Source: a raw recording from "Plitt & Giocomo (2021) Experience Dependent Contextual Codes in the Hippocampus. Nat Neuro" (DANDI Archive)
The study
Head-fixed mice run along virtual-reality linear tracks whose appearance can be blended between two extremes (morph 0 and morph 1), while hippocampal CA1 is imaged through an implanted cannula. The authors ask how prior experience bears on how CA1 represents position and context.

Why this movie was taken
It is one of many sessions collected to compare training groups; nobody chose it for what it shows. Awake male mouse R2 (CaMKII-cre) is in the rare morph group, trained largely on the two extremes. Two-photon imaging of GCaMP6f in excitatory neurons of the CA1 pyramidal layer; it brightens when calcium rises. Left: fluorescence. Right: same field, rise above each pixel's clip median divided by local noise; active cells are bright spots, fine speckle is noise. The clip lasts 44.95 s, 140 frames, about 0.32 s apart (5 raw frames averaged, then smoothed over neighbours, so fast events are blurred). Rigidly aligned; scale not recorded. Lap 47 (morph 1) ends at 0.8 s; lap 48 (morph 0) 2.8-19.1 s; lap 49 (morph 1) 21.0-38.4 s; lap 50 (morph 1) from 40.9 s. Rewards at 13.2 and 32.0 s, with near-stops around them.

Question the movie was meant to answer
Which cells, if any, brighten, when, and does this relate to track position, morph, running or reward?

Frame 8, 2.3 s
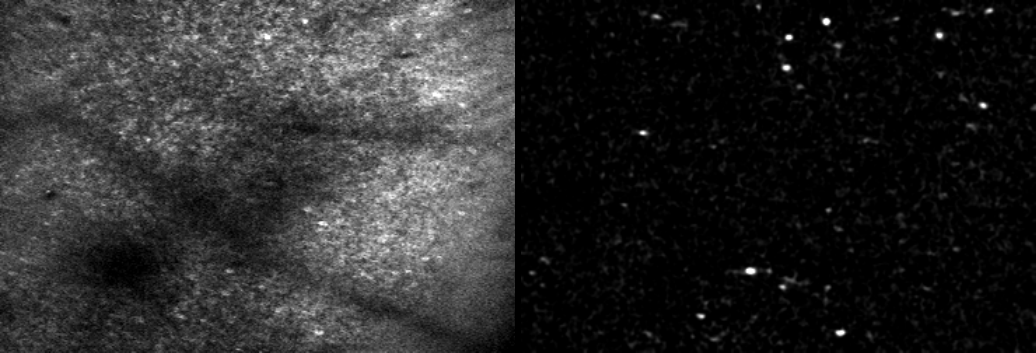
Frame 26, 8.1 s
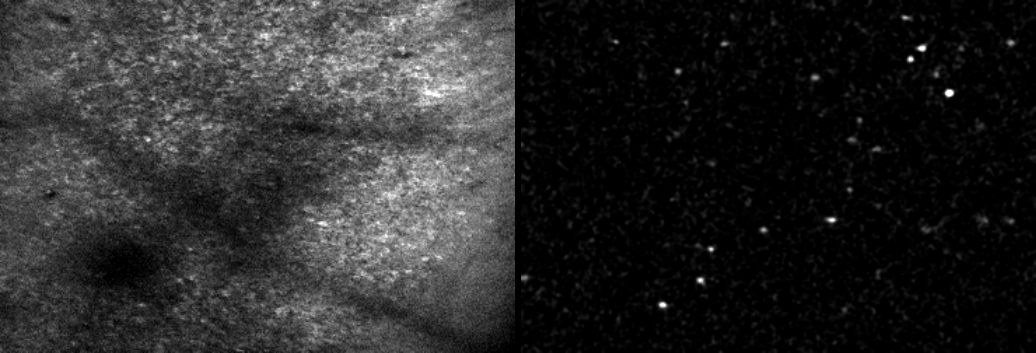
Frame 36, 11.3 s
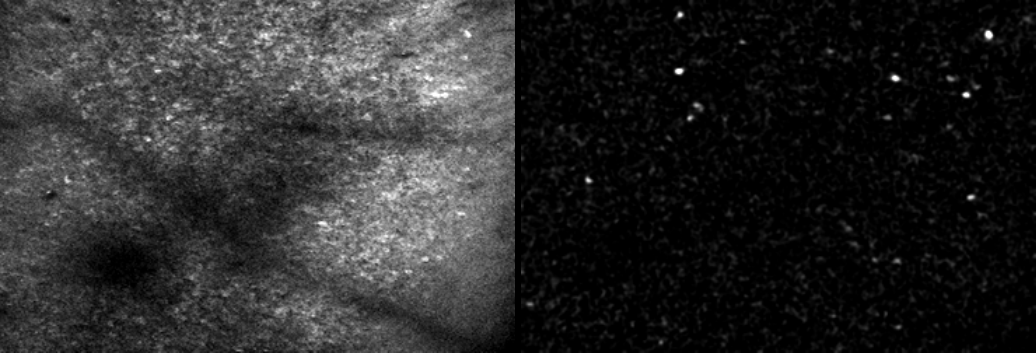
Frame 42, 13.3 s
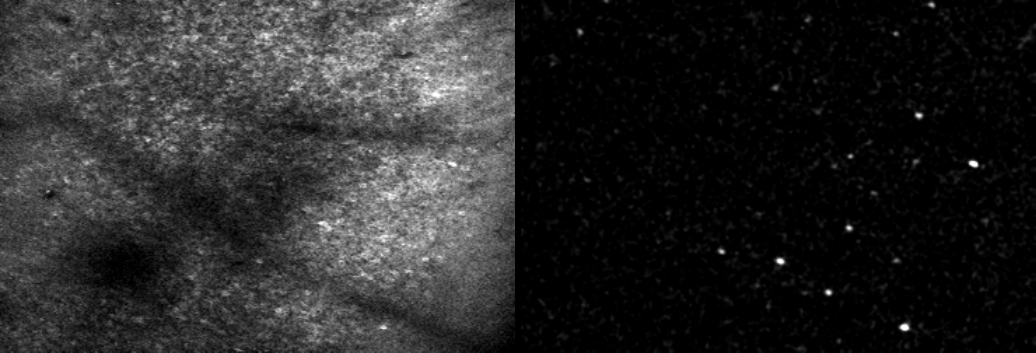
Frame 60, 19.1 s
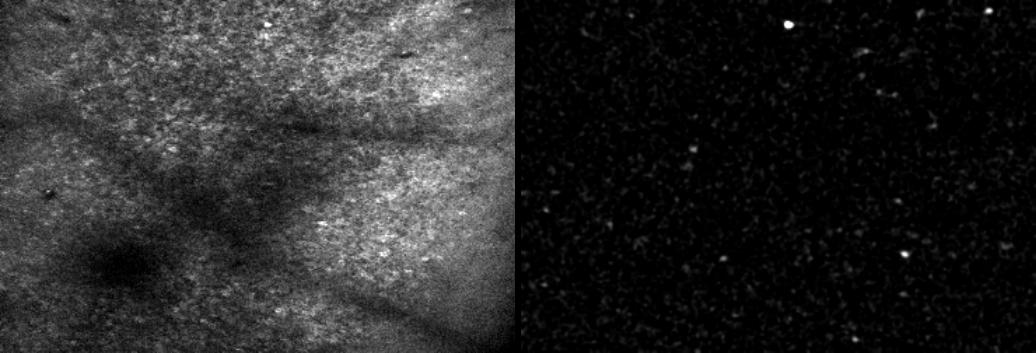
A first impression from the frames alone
Between-track CA1 activity may carry a trace of the morph just left. From the notes, about a dozen cells active around the gap after lap 47 fire again, mostly in the same order, in the gap after lap 49. Both gaps follow morph 1. The gap after lap 48 (morph 0) shares only a few cells with them. Speed is near 40 cm/s around all three gaps, so running alone does not explain the difference. CA1 may keep a context-dependent sequence going where no track scene is available (inference). Alternatives are calcium decay carried over from the track end, which the onsets and peaks 0.4 s or more after lap end partly oppose, and unreliable firing. The gap after lap 49 precedes morph 1 and the gap after lap 47 precedes morph 0, so the shared factor here is the preceding track, not the coming one.

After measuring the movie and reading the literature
Brief echo of the virtual track just left
Just as a mouse leaves a virtual track, the active hippocampal cells depend on which track it was (4 of 4 recordings that could be compared, 3 mice), but beyond about a second this held in only 2 of the 4, and not in the recording where it was first noticed.

What cannot be tested comes first. Showing a memory of the track just left needs many gaps matched for speed, reward and next morph. Each clip offers one pair of gaps after the same morph, so the cause stays open.

CA1 cells remap between the extreme tracks, so each track's end has its own active cells. Does that identity outlive the track? Recurrence is real: gaps 1 and 3, both after morph 1, share 36 cells (59 and 58 active) where about 9 are expected. The gap after morph 0 shares 23 and 20, well above chance, so the first reader's contrast was too sharp.

At lap end, onset patterns match at 0.63 after the same morph and 0.12 for both mixed pairs. By 1.0-1.6 s the values are 0.29, 0.33 and 0.27. Cells silent at the preceding lap end and starting 1.0 s or more later show no same-morph advantage: 7 of 58 shared, against 8 of 54 and 11 of 46. Shared order is strong with all shared cells (rho 0.68) and absent in those peaking inside both gaps (0.02). Speeds were 39, 48 and 40 cm/s, grouped as the morphs are.

Across clips, lap-end likeness appears in 4 of 4 (3 mice), but part of that window is still on the track. Beyond 1 s, the same-morph pair leads in 2 of 4, R3 and R4, and in neither R2 clip. R3 is the strongest case for a lasting trace (10 of 36 new-onset cells against 3 of 41 and 3 of 35), but its contrasting gap followed an unrewarded lap and a long timeout. R4's new-onset cells show no advantage.

Calcium decay explains less than I first thought: in simulation, onset values end by 0.38 s, though raw traces linger for 0.8-1.7 s. Decay and averaging can inflate raw overlap early in the gap, not onset similarity after 1 s.

Late gaps may turn towards the next track. After its start, 3 of 4 pairs sharing the next morph are the most alike, all from R2; R3's is not (0.05). Before the start it is 2 of 4, in one session where speed sorts the gaps the same way. This is a lead only.

Nearest opened work: gerbil CA1 predicts the preceding maze during VR pauses (PMC11978360); mouse CA1 carries trial identity through ambiguous stretches (PMC11964937). The source paper could not be opened.

Verdict: a short, morph-specific echo at track exit is seen. A lasting trace is not shown in this movie and not excluded in R3.

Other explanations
(a) Trace of the preceding morph held beyond 1 s. For: 2 of 4 clips; R3 10 of 36 new-onset cells shared v 3 of 41 and 3 of 35 (CIs exclude 0). Against: both R2 clips; R4 new-onset overlap 10 of 37 v 8 of 39 and 10 of 38. R3's odd gap followed an unrewarded lap with a 10.8 s timeout; R4's value uses a chosen lag, and at fixed alignment there is no advantage. About 15% for the main clip, 35% in some mice.

(b) Calcium decay and frame blur. For: raw traces can stay above 30% of peak for 0.8-1.7 s, so the first reader's counts and order are exposed. Against: onset measure ends by 0.38 s, so decay does not explain onset similarity later. About 40% as a major part of the raw 36-cell overlap; under 10% for likeness past 1 s.

(c) Running speed. For: main 39/48/40; R2's other session 55/67/70/59, where the alike late pairs (2-3, 1-4) are also the speed-matched ones. Against: R4, where 1 and 3 (31 v 46 cm/s) match at lap end and speed-matched 1 and 2 do not. About 10% for the lap-end effect; not separable from next morph in R2's other session.

(d) Sight or anticipation of the next track. For: 3 of 4 same-next pairs after the start, 2 of 4 before. Against: R3 0 of 1, R4's 0.57 pair, speed confound. About 40% for late-gap structure in R2; not claimed for other mice. Gap length fits 1.2 s plus 38 cm (14 short gaps, r 0.87), compatible with a blank then an approach, but that is inference.

(e) Reward or timeout. Possible for R3; not for laps 48 v 49, both rewarded. About 5% for the main clip, 35% for R3.

(f) Motion or display artefact: under 3%; recurrence is cell-specific at matching epochs, largest shift 1.1 px.

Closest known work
Nearest opened: PMC11978360 (passages). Linear decoding of CA1/CA3 activity in pauses predicts the preceding trial, including gerbil CA1 in 20 s pauses between two VR mazes, with no working-memory demand and the next maze random. Same: preceding-context information in CA1 between VR laps. Differs: electrophysiology, stationary reward pause, sparse events slightly above chance; here running gaps of about 2 s, mice, imaging.

PMC11964937 (passages opened): mouse CA1 two-photon, two similar VR tracks, 2 s dark teleportation. Same: gap activity joins trial end to trial start; trial identity carried through ambiguous stretches. Differs: there track ends and starts stay highly correlated across trial types; here lap ends differ by morph.

PMC7229120 (passages opened): CA1 splitter cells carry prior trajectory in continuous alternation; freely moving mice, no VR gap.

PMC5575492 (abstract only): model of flickering to the earlier map after a cue switch.

Left as new: only the time course of morph-specific likeness in these short gaps, unproved as memory.

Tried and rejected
Motion or display artefact. Chance recurrence. Fixed-time windows without lag search gave 1-3 0.13 v 1-2 0.38 at +0.9 to +1.4 s; I relied on best-lag values, which still show no same-morph advantage after 1 s but can borrow frames up to 0.8 s away. Pooled exclusion of cells active at any lap end gave overlaps 10 (1-3), 8 (1-2), 5 (2-3), and in R3 9, 5, 4, leaning slightly towards the first reader. First gap fit with rough speeds replaced by a check. My first draft gave decay too large a role and wrote of a general hand-over to the next track; the simulation and R3 do not support either, so both were narrowed.

Processing: raw frames were averaged by 5 and smoothed 1-2-1; this can stretch lap-end activity into the first second of the gap and blur order, but cannot create cell-specific recurrence 37 s apart. The 45 s excerpt limits the main clip to three gaps, so chance agreement between two laps cannot be ruled out as the source of the pair differences.

